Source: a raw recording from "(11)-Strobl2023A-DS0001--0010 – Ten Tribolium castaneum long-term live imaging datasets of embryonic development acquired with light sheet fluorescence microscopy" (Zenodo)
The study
A collection of ten recordings of untreated transgenic red flour beetle embryos, filmed during blastoderm formation. Six express labelled alpha-tubulin only; four express labelled histone and labelled alpha-tubulin. The collection documents nuclear divisions and microtubules in living embryos.

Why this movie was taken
It is one of the two-colour recordings, made as a general record rather than to test a treatment. One living, dechorionated embryo, inferred to be double homozygous Gruul #8, is shown. Green: H2B-mEmerald (chromatin). Red: mRuby2-tagged alpha-tubulin (microtubules and free tubulin). Line and colour assignment are inferred. There is no stimulus. 41 frames, 6 min apart, 0 to 240 min; recording starts about 15-16 h after egg laying (mostly at 20 C), just before the 10th nuclear division. About 1.29 µm per pixel. Each frame is a z maximum projection from one direction, so depth is lost. The long axis is vertical; which end is anterior and which side faces the camera are unknown. The right side is dimmer, probably from one-sided illumination. Brightness was adjusted by the authors, possibly per time point, and is not quantitative. The time stamp and scale bar are blacked out.

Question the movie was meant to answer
How do the number, arrangement and appearance of the nuclei, and the distribution of tubulin, change over these 4 h, and how is any change timed across the visible surface?

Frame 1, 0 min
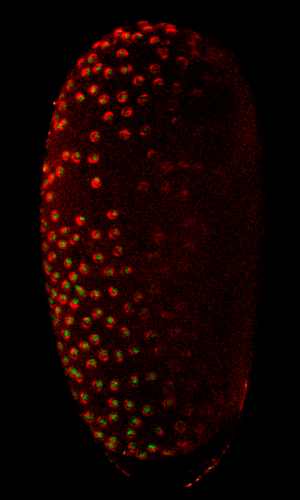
This is a Tribolium embryo that is still, in effect, one large cell. Its nuclei share cytoplasm, and each travels with its own cytoplasmic island and microtubules as an energid. In this species, energids reach the surface after early divisions in the yolk, then multiply there in roughly synchronous or wave-like cycles before membranes enclose them as cells. Centrosomes organise the microtubules that space the nuclei and, at each mitosis, rebuild into spindles. H2B-mEmerald follows chromatin through condensation and separation, while mRuby2-alpha-tubulin follows both polymer and free tubulin, so the recording can time each division across the surface.

The energids have already reached the surface but are sparse, separated by several nuclear diameters, and one stretch toward one end is notably emptier, so coverage is uneven. The far flank is too dim to count. Most nuclei hold grainy chromatin inside a ring or crescent of tubulin, which indicates perinuclear microtubules and tubulin largely excluded from the nucleus. I see no clear spindles or separating chromatid sets, which fits interphase or early prophase. Some chromatin is compact, particularly in the more crowded half, so those nuclei may be preparing for the expected tenth division, though resolution leaves the exact phase uncertain.

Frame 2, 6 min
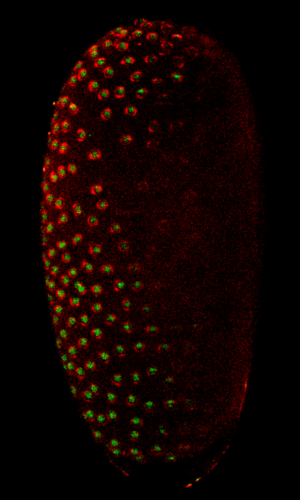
The energids are moving into mitosis, probably the expected tenth division, but chromosome separation is not yet visible. Many tubulin rings have opened into two caps on opposite sides of the chromatin, as expected when duplicated centrosomes move apart and gather microtubules at two poles. The chromatin between them is more distinct and compact, and near the sparsely populated end a few nuclei carry a dense bar, suggesting late prophase or prometaphase, perhaps an early metaphase plate. Others still have grainy chromatin in a nearly closed ring, so entry is only roughly synchronous; I cannot make out a clear wave. Condensation is judged from shape, since brightness may have been rescaled.

The energids have also shifted, and the emptier stretch is now partly occupied. With no paired daughter nuclei there, this is more likely rearrangement, or arrival from deeper, than division. Cortical flow or microtubule-based spacing could move them, but six-minute sampling leaves individual paths uncertain.

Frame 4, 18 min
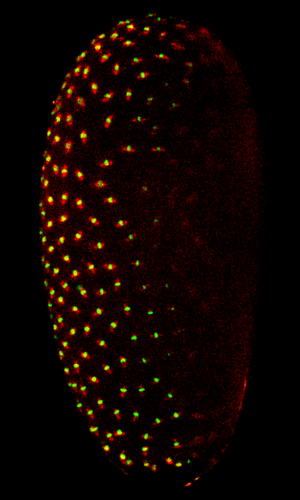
The surface energids have now built mitotic spindles almost everywhere, so the expected tenth division has reached prometaphase to metaphase. Once the nuclear envelope becomes permeable, microtubules can reach the chromosomes. Accordingly, the tubulin caps have become tapered half-spindles flanking small, dense H2B-mEmerald masses, often bars across the spindle axis. A few nuclei remain grainy, and I see no clear separation of sister chromatids.

Most nuclei were still grainy at 12 min, so compaction and spindle assembly took about six minutes or less. The pole opposite the formerly empty stretch had already compacted its chromatin by then, suggesting that it leads slightly. My tentative early-metaphase reading at 6 min was probably premature: those bars may have been nuclei seen obliquely.

While they condense, the energids of the half toward that leading pole stream together toward it, by about 20 µm between 6 and 18 min, and the pole itself bulges outward by roughly 10 µm; nuclei of the other half move far less. Neighbours travelling together over half the egg fit a cortical or cytoplasmic flow better than local microtubule repulsion. In Drosophila, flows driven by cortical contraction spread nuclei along the axis in earlier cycles (PMC10645513). Many spindles lie along the surface, which would keep both daughters cortical.

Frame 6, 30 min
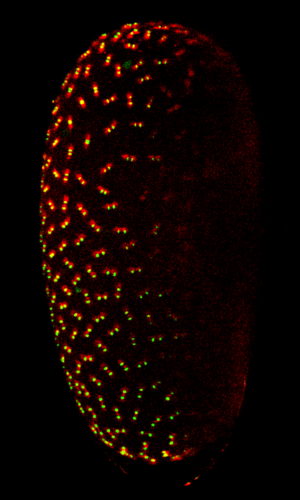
The surface energids have passed from metaphase into anaphase, so the expected tenth division is now separating its chromosomes. At 24 min nearly every resolvable nucleus still held one compact plate, including those that had been grainy at 18 min. Now most hold two H2B-mEmerald spots lined up along the spindle, with tubulin mainly on their poleward sides. Cohesin cleavage and shortening kinetochore microtubules probably drive this split, which took six minutes or less.

The pole opposite the formerly empty stretch has mostly well-separated pairs, while a few nuclei nearer the other pole remain single masses or closely spaced pairs. This supports the slight lead suggested earlier, perhaps from a wave of Cdk1 inactivation, though local timing differences would also fit.

Both ends of the embryo draw inward after 24 min, by about 12 µm at the lagging pole and 6 µm at the other, and energids in the lagging half shift toward mid-embryo with it. The two ends move in opposite directions, so sliding of the whole egg cannot explain this, although tilting could shorten its outline. Cortical contraction linked to mitotic exit is a plausible cause, but no cortical marker shows it.

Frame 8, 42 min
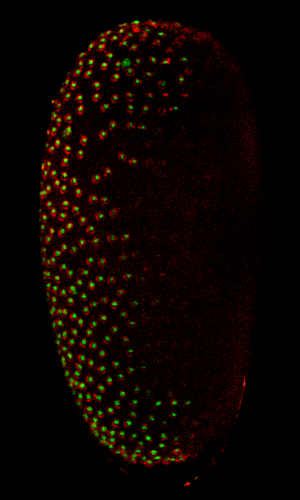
The surface energids have finished the expected tenth division and are rebuilding interphase nuclei, roughly doubling the nuclei in well-lit regions. At 36 min, sister chromatin masses were farther apart and joined by a thin tubulin bridge, as expected when anaphase B slides midzone microtubules apart. By 42 min nearly all bridges have gone and tubulin rings or crescents surround each daughter. The H2B-mEmerald masses are larger but still fairly compact, so nuclear envelopes are probably re-forming while chromatin decondenses. No membranes are labelled, but bridge loss alone need not mean cytokinesis.

The leading pole had already lost most bridges by 36 min, and a few bar-like tubulin figures persist near the other, so its lead is at most about one frame. Sisters now blend into a more even array, probably spaced by their asters. Far-flank spots fade as chromatin decondenses, supporting detectability as one reason they appeared earlier. A few large, diffuse chromatin patches formed no visible spindle; they may be deeper yolk nuclei.

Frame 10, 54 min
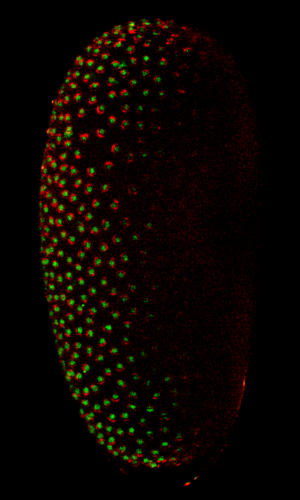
The surface energids have settled into the interphase after the expected tenth division. Each nucleus is rebuilding: between 42 and 54 min the compact H2B-mEmerald masses grow into larger, lumpy ones, as expected when chromatin decondenses and nuclear import swells the nucleus. Most nuclei keep tubulin as a perinuclear crescent, and some have patches on two sides, which could mean that centrosomes are already separating for the next cycle. I see no plates, anaphase pairs or clear rise in nuclear number, so this is growth and spacing rather than division.

Nuclei near the poles drift only a few micrometres, but mid-embryo nuclei stream together toward the sparse stretch by roughly 15-20 µm in these 12 min, narrowing it without closing it. Large groups of neighbours move the same way at 1-1.5 µm per minute, which fits a cortical or cytoplasmic flow better than repulsion between neighbouring asters alone. With both poles now in interphase, the earlier timing difference is hard to see.

Bar-like tubulin still marks a few positions near the lagging pole's dim margin, so not all such bars need be late spindle remnants, as I implied; some may be crescents seen edge-on. The large diffuse chromatin patches persist without spindles.

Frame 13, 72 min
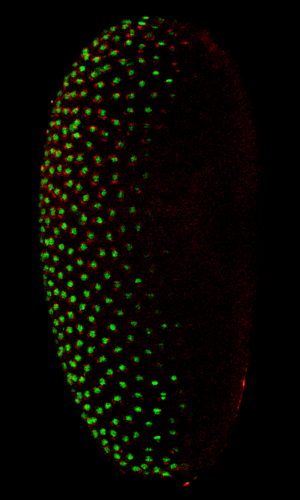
The surface energids are still in interphase, but look increasingly prepared for another division. The H2B-mEmerald masses become fuller and more lobed, as expected if nuclei import histones and replicate DNA. Their rising brightness alone is no proof, since display may have been rescaled. Tubulin shifts from one broad crescent to smaller patches, often on opposite sides of the chromatin, resembling the stage just before the last spindles formed. Duplicated centrosomes are probably separating while perinuclear microtubules reorganise. I see no convincing metaphase plates or widespread sister pairs, so mitosis has not clearly begun.

The sparse stretch fills without division, mainly because energids on its mid-embryo side keep streaming into it, by about 13 µm along the egg and mostly before 66 min. Those on its polar side do not close in from the other end; they slide toward the dim flank and slightly poleward. This one-sided, collective movement then dies away, which fits a flow that relaxes during interphase, with asters perhaps evening the final spacing; neither force is shown. Neither pole clearly leads. The large diffuse chromatin patches persist without spindles, which still fits deeper yolk nuclei, but overlapping nuclei remain possible in projection.

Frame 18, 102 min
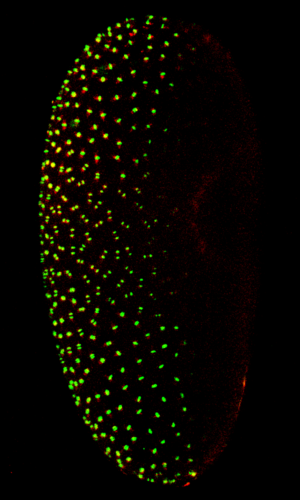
The surface energids have entered another division, probably the eleventh, and this time mid-embryo leads. Until 84 min nuclei stay large and lobed; by 90 min many mid-embryo nuclei are compact while those near the pole beside the formerly sparse stretch, and some toward the other, still look grainier. By 96 min almost all are dense. Tubulin now overlaps the chromatin, as expected once the envelope becomes permeable and spindle microtubules enter.

At 102 min a broad central band holds closely spaced sister pairs, so it is in anaphase, whereas most nuclei toward both poles remain single, many as metaphase plates flanked by tubulin. A few nuclei at the very tip of the pole that led the last division are already paired too, with plates between them and the central band. Anaphase may thus start at two sites, perhaps through spreading Cdk1 inactivation, although a graded cell-cycle clock would look similar. Anaphase recurs about 72 min after the last one.

The large diffuse chromatin patches stay faint and uncondensed while their neighbours divide, which favours deeper yolk nuclei outside this cycle over overlapping surface nuclei.

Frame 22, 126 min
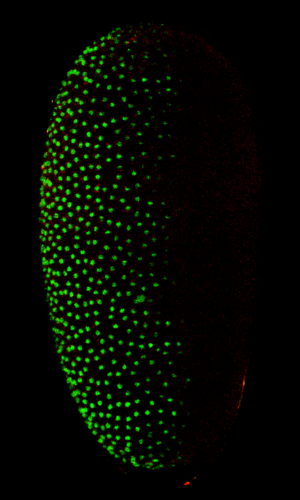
The surface energids have completed this division, probably the eleventh, and are back in early interphase at roughly twice the density. By 108 min the remaining polar nuclei had also split, and sister masses across the surface were linked by tubulin bridges, the anaphase midzones. Most of each polar region therefore trails mid-embryo by about one frame. Most bridges are gone by 114 min, with thin ones persisting mainly toward the poles. The daughters then spread into an even, near-regular array while their H2B-mEmerald masses grow and become lobed, as expected when envelopes re-form and chromatin decondenses. Fading tubulin fits spindle disassembly, although rescaling could contribute.

Both ends of the embryo draw inward again after 114 min, by about 13-15 µm each by 126 min, carrying the polar nuclei toward mid-embryo. The first retraction began around anaphase, whereas this one follows it, so the coupling to mitosis is looser than I suggested. Opposite movement of the two ends again rules out sliding of the egg; contraction of the cortex after mitotic exit remains a guess.

A large grainy chromatin mass becomes visible among the mid-embryo daughters from 114 min, with no visible spindle of its own. It may be a yolk nucleus nearing the surface, or clustered nuclei.

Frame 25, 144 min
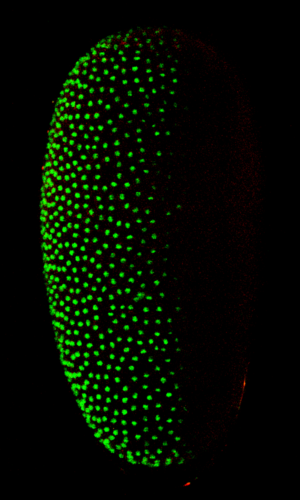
The surface energids remain in the interphase after the probable eleventh division. Nuclei become slightly fuller, and many stay lobed, which fits continued histone import and DNA replication after the main decondensation, although part of their gain in brightness may be rescaling. Individual nuclei keep their neighbours over much of the surface, with no plates, sister pairs or spindles. Those near both poles still drift together toward mid-embryo, by about 8 µm over these 18 min, and more slowly toward the end, so the inward movement that followed division is dying away. The few extra nuclei toward the dim flank and around one pole therefore probably reflect better detectability or small displacements, not division.

Tubulin is now only faint specks between and beside nuclei, without the clear crescents of the previous interphase. Smaller asters around more crowded nuclei could contribute, but the weak signal cannot show that microtubules have been lost. At 42 min after mid-embryo anaphase, the absence of mitotic entry fits the earlier 72-min interval.

The large grainy chromatin mass loosens into a fainter, irregular cluster while its neighbours stay compact. A yolk nucleus sinking or changing shape, or clustered nuclei separating, would fit.

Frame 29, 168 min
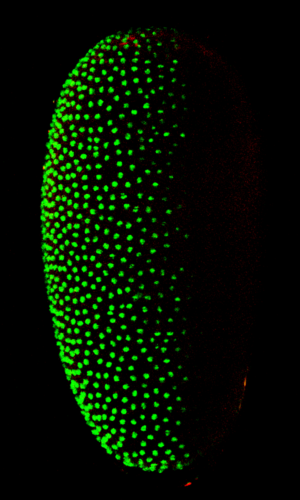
The surface energids are still in interphase, and this one is outlasting the last. Mid-embryo nuclei are now about 66 min past anaphase, a point by which nearly all had condensed in the previous cycle, yet they remain full, rounded or lobed, with no plates, sister pairs or spindles. A slowing cycle is known from other insect embryos nearing cellularisation, where longer DNA replication and Chk1 delay mitosis; that cause is a guess here.

Nuclei over the mid-embryo and the lower-density flank mostly keep their neighbours, so the few extra spots toward the dim side probably reflect detectability or small displacement. One pole, drawn inward after the last division, has eased outward by roughly ten micrometres, as expected if cortical tension relaxes.

At the opposite pole, tubulin patches persist and become more distinct without condensed chromatin beside them, so they do not show mitotic entry; their nature is unclear. The grainy mid-embryo chromatin cluster continues to fade in place, which still fits a yolk nucleus sinking.

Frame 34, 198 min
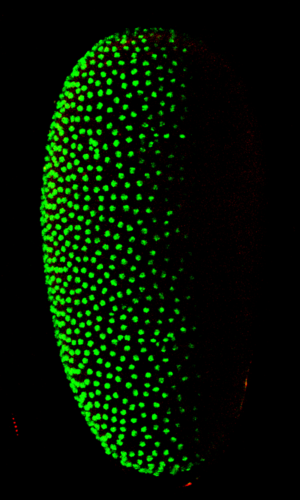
The surface energids remain in interphase after the probable eleventh division. At least 96 min have passed since mid-embryo anaphase, against about 72 min between the previous two anaphases, so this cycle is clearly longer. Nuclei become slightly fuller and more conspicuously lobed, some with several distinct clumps. Continued DNA replication and histone import would fit, as would early chromatin reorganisation before a twelfth division, since large lobed nuclei also preceded the last one. No compact plates or widespread sister pairs appear, however, so mitosis has not visibly begun.

Most nuclei keep their neighbours. A small group between mid-embryo and the tubulin-rich pole draws closer together, but it was already a group at 168 min, so this is local crowding rather than division. More nuclei near the dim flank probably reflect detectability.

The polar tubulin patches weaken by 198 min without local mitosis, again arguing against spindles. The grainy mid-embryo chromatin cluster has nearly vanished, consistent with a yolk nucleus sinking, although dispersal remains possible.

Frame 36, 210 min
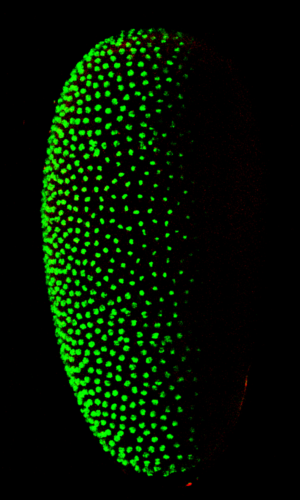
The surface energids are now entering the next mitosis, probably the twelfth, and mid-embryo leads again. At 198 min its nuclei were large and lobed; by 204 min some toward the dim flank look grainy or hollow, as in prophase when chromatin gathers into separate threads. By 210 min a broad mid-embryo band, centred slightly toward the tubulin-rich pole, holds small, dense H2B-mEmerald masses, some short bars, suggesting prometaphase or early metaphase. Nuclei toward both poles stay large and lobed, many with clumped or cleft chromatin, so they may be in prophase. I see no widespread sister pairs.

Mid-embryo last condensed at about 90 min, so this cycle took roughly 120 min, against about 72 before. The same central lead suggests that a spreading Cdk1 activation wave, or a graded clock, now times entry as well as anaphase. Tubulin is too faint to show spindles here, so the stage rests on chromatin shape, which display rescaling is unlikely to mimic regionally.

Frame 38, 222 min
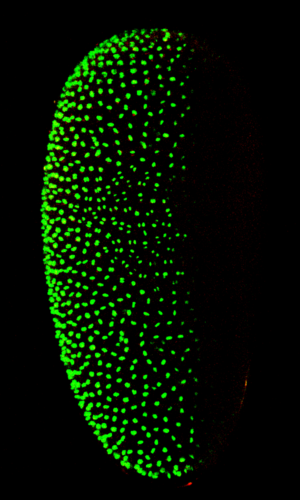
The mid-embryo energids have entered anaphase of the probable twelfth division. At 216 min they hold short chromatin bars, as expected for metaphase plates; by 222 min a broad central band holds small, closely spaced sister pairs. This band nearly matches the region condensed at 210 min, so compaction to separation again takes about 12 min. Anaphase recurs after about 120 min, against 72 before, so the added time lies mainly in interphase.

The condensation front meanwhile moves poleward, leaving plates beside the anaphase band. Nuclei near both poles stay lobed at 216 min and mostly compact by 222 min, although some at the tubulin-rich pole remain rounded. The poles thus trail by about two frames, against one last time. In Drosophila, Chk1 slows Cdk1 waves as cycles lengthen; something similar is a guess here, and a graded clock remains possible.

Faint tubulin specks now flank some plates and are probably spindle poles.

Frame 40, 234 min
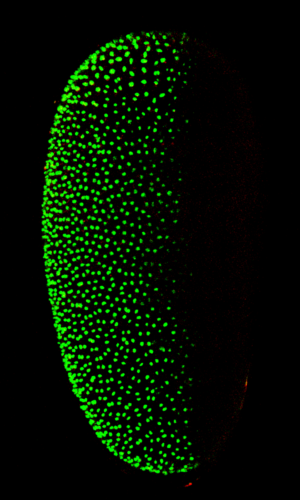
The energids are carrying anaphase poleward, and the probable twelfth division is now complete except near the tubulin-rich pole. The divided band widens in both directions by 228 min, with metaphase plates ahead of it. At the very tip of the opposite pole, however, several nuclei already hold sister pairs by 228 min while plates still lie between them and the band. Anaphase therefore also begins at that tip, as it seemed to at 102 min. By 234 min the plates between have split, whereas many nuclei at the tubulin-rich pole are still single, large masses or plates, with pairs appearing at their border.

This helps explain the asymmetry: toward the opposite pole about a third of the egg divides in the last six minutes, flanked by divided nuclei on both sides, while the band gains much less toward the tubulin-rich one. Cdk1 waves from two sites, or a graded clock with two early regions, would both fit. The tubulin-rich pole therefore trails by more than the two frames I gave both poles.

Mid-embryo daughters are already spreading into a dense, even array with slightly fuller chromatin, so nuclei are probably re-forming there. Both ends also draw inward slightly after 228 min, a third retraction near division, consistent with cortical contraction.

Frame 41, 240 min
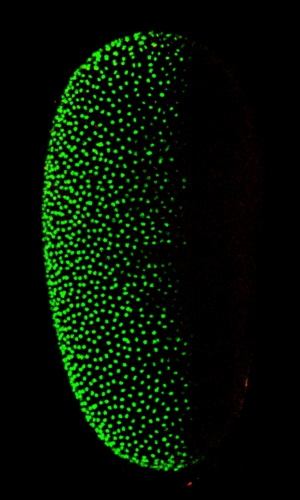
The energids at the tubulin-rich pole have now divided too, so the probable twelfth division has swept the whole visible surface. The large single masses and plates there at 234 min have been replaced by smaller, more numerous H2B-mEmerald masses, some still close sister pairs. Mid-embryo reached anaphase by 222 min, so this pole trails by two to three frames, against about one last time. The last undivided cap, roughly a sixth of the egg's length, divided within six minutes, so the front did not stall at this pole; uneven timing remains compatible with a graded clock or a Cdk1 wave.

Elsewhere, daughters keep spreading into a dense array, and many mid-embryo nuclei toward the dim flank become softer and slightly grainy, as expected when chromatin decondenses. A few broad masses are probably daughters too close to resolve.

The recording thus covers three surface divisions, each roughly doubling density, with the second cycle lengthened. With tubulin faint and membranes unlabelled, it cannot show whether cellularisation has begun.

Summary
This syncytial Tribolium embryo multiplies surface energids within shared cytoplasm: chromatin condenses, microtubules form spindles, sisters separate, and daughters re-form and spread.

The sparse energids at 0 min opened their tubulin rings into polar caps by 6 min, built spindles by 18 min and reached anaphase by 30 min, in the expected tenth division. Between 42 and 66 min mid-embryo nuclei streamed together, by 15-20 µm in the first 12 min, and filled the emptier stretch without dividing. Mid-embryo led the probable eleventh division, in anaphase at 102 min, together with a few nuclei at the tip of the pole that had led before; the rest followed by 108 min. The next interphase was longer: mid-embryo condensed by 210 min and reached anaphase by 222 min, about 120 min after the previous one, against 72 min before. Condensation to anaphase still took about 12 min, so interphase accounts for most of the delay. The former leading pole's tip divided by 228 min, ahead of the zone beside it, and the other pole last, by 240 min. In Drosophila, late-replicating DNA lengthens S phase as early cycles slow (PMC5963817); that, with Chk1 signalling, is plausible but not shown here.

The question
The movie answers it clearly for well-lit nuclei, but only partly overall. Counts in one fixed well-lit window rose from about 62 to 124, 250 and 440 (24, 42, 150 and 240 min); the last step, about 1.7-fold, is probably undercounted where sisters overlap. Chromatin cycled between large, lobed masses and compact plates and pairs (198 to 222 min). Timing changed from near-synchrony with a slight polar lead (24 to 36 min) to a central lead joined by that pole's tip, with most polar nuclei trailing by about one frame (102 to 108 min), then by up to two or three (210 to 240 min).

Tubulin's change from rings to spindles, midzone bridges and crescents is clear mainly early (0 to 54 min), with spindles and bridges seen again at 96 to 114 min. Its later fading also occurs in three sibling recordings. In one, a fixed bright patch kept its size from 72 min while tubulin fell several-fold, so uniform rescaling is an unlikely sole cause; bleaching or a real decline remains possible. The dim flank cannot be counted.

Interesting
1. One pole led the first division, and its tip divided early again in the next two, when mid-embryo also led; the opposite pole was late in the first and last in the third. All three siblings also lengthened their later cycle, to about 100 min, but their leading region differed, from one pole to near mid-embryo, so no single fixed region sets the start. I am fairly sure of the pattern, not the cause. Test it with a Cdk1 sensor at controlled temperature, and with a barrier between regions: a wave should stop, whereas a graded clock should continue.

2. Large diffuse chromatin patches stayed uncondensed while neighbours divided, and one faded between 144 and 198 min. They may be yolk nuclei outside the surface cycle; moderately sure. Depth-resolved tracking, DNA-content measurement and S-phase labelling would test this.

3. Both ends drew inward near each division, by about 5-15 µm, around anaphase first and afterwards later, and nuclei moved in large groups: toward the leading pole before the first anaphase, toward the sparse stretch after it, and toward mid-embryo after the second. The ends moved in opposite directions, so the egg did not simply slide. Cell-cycle-linked cortical contraction and flow could do this, as in early Drosophila (PMC10645513); fairly sure of the movement, not its cause. Image myosin and a fixed eggshell reference, then inhibit Rho kinase.

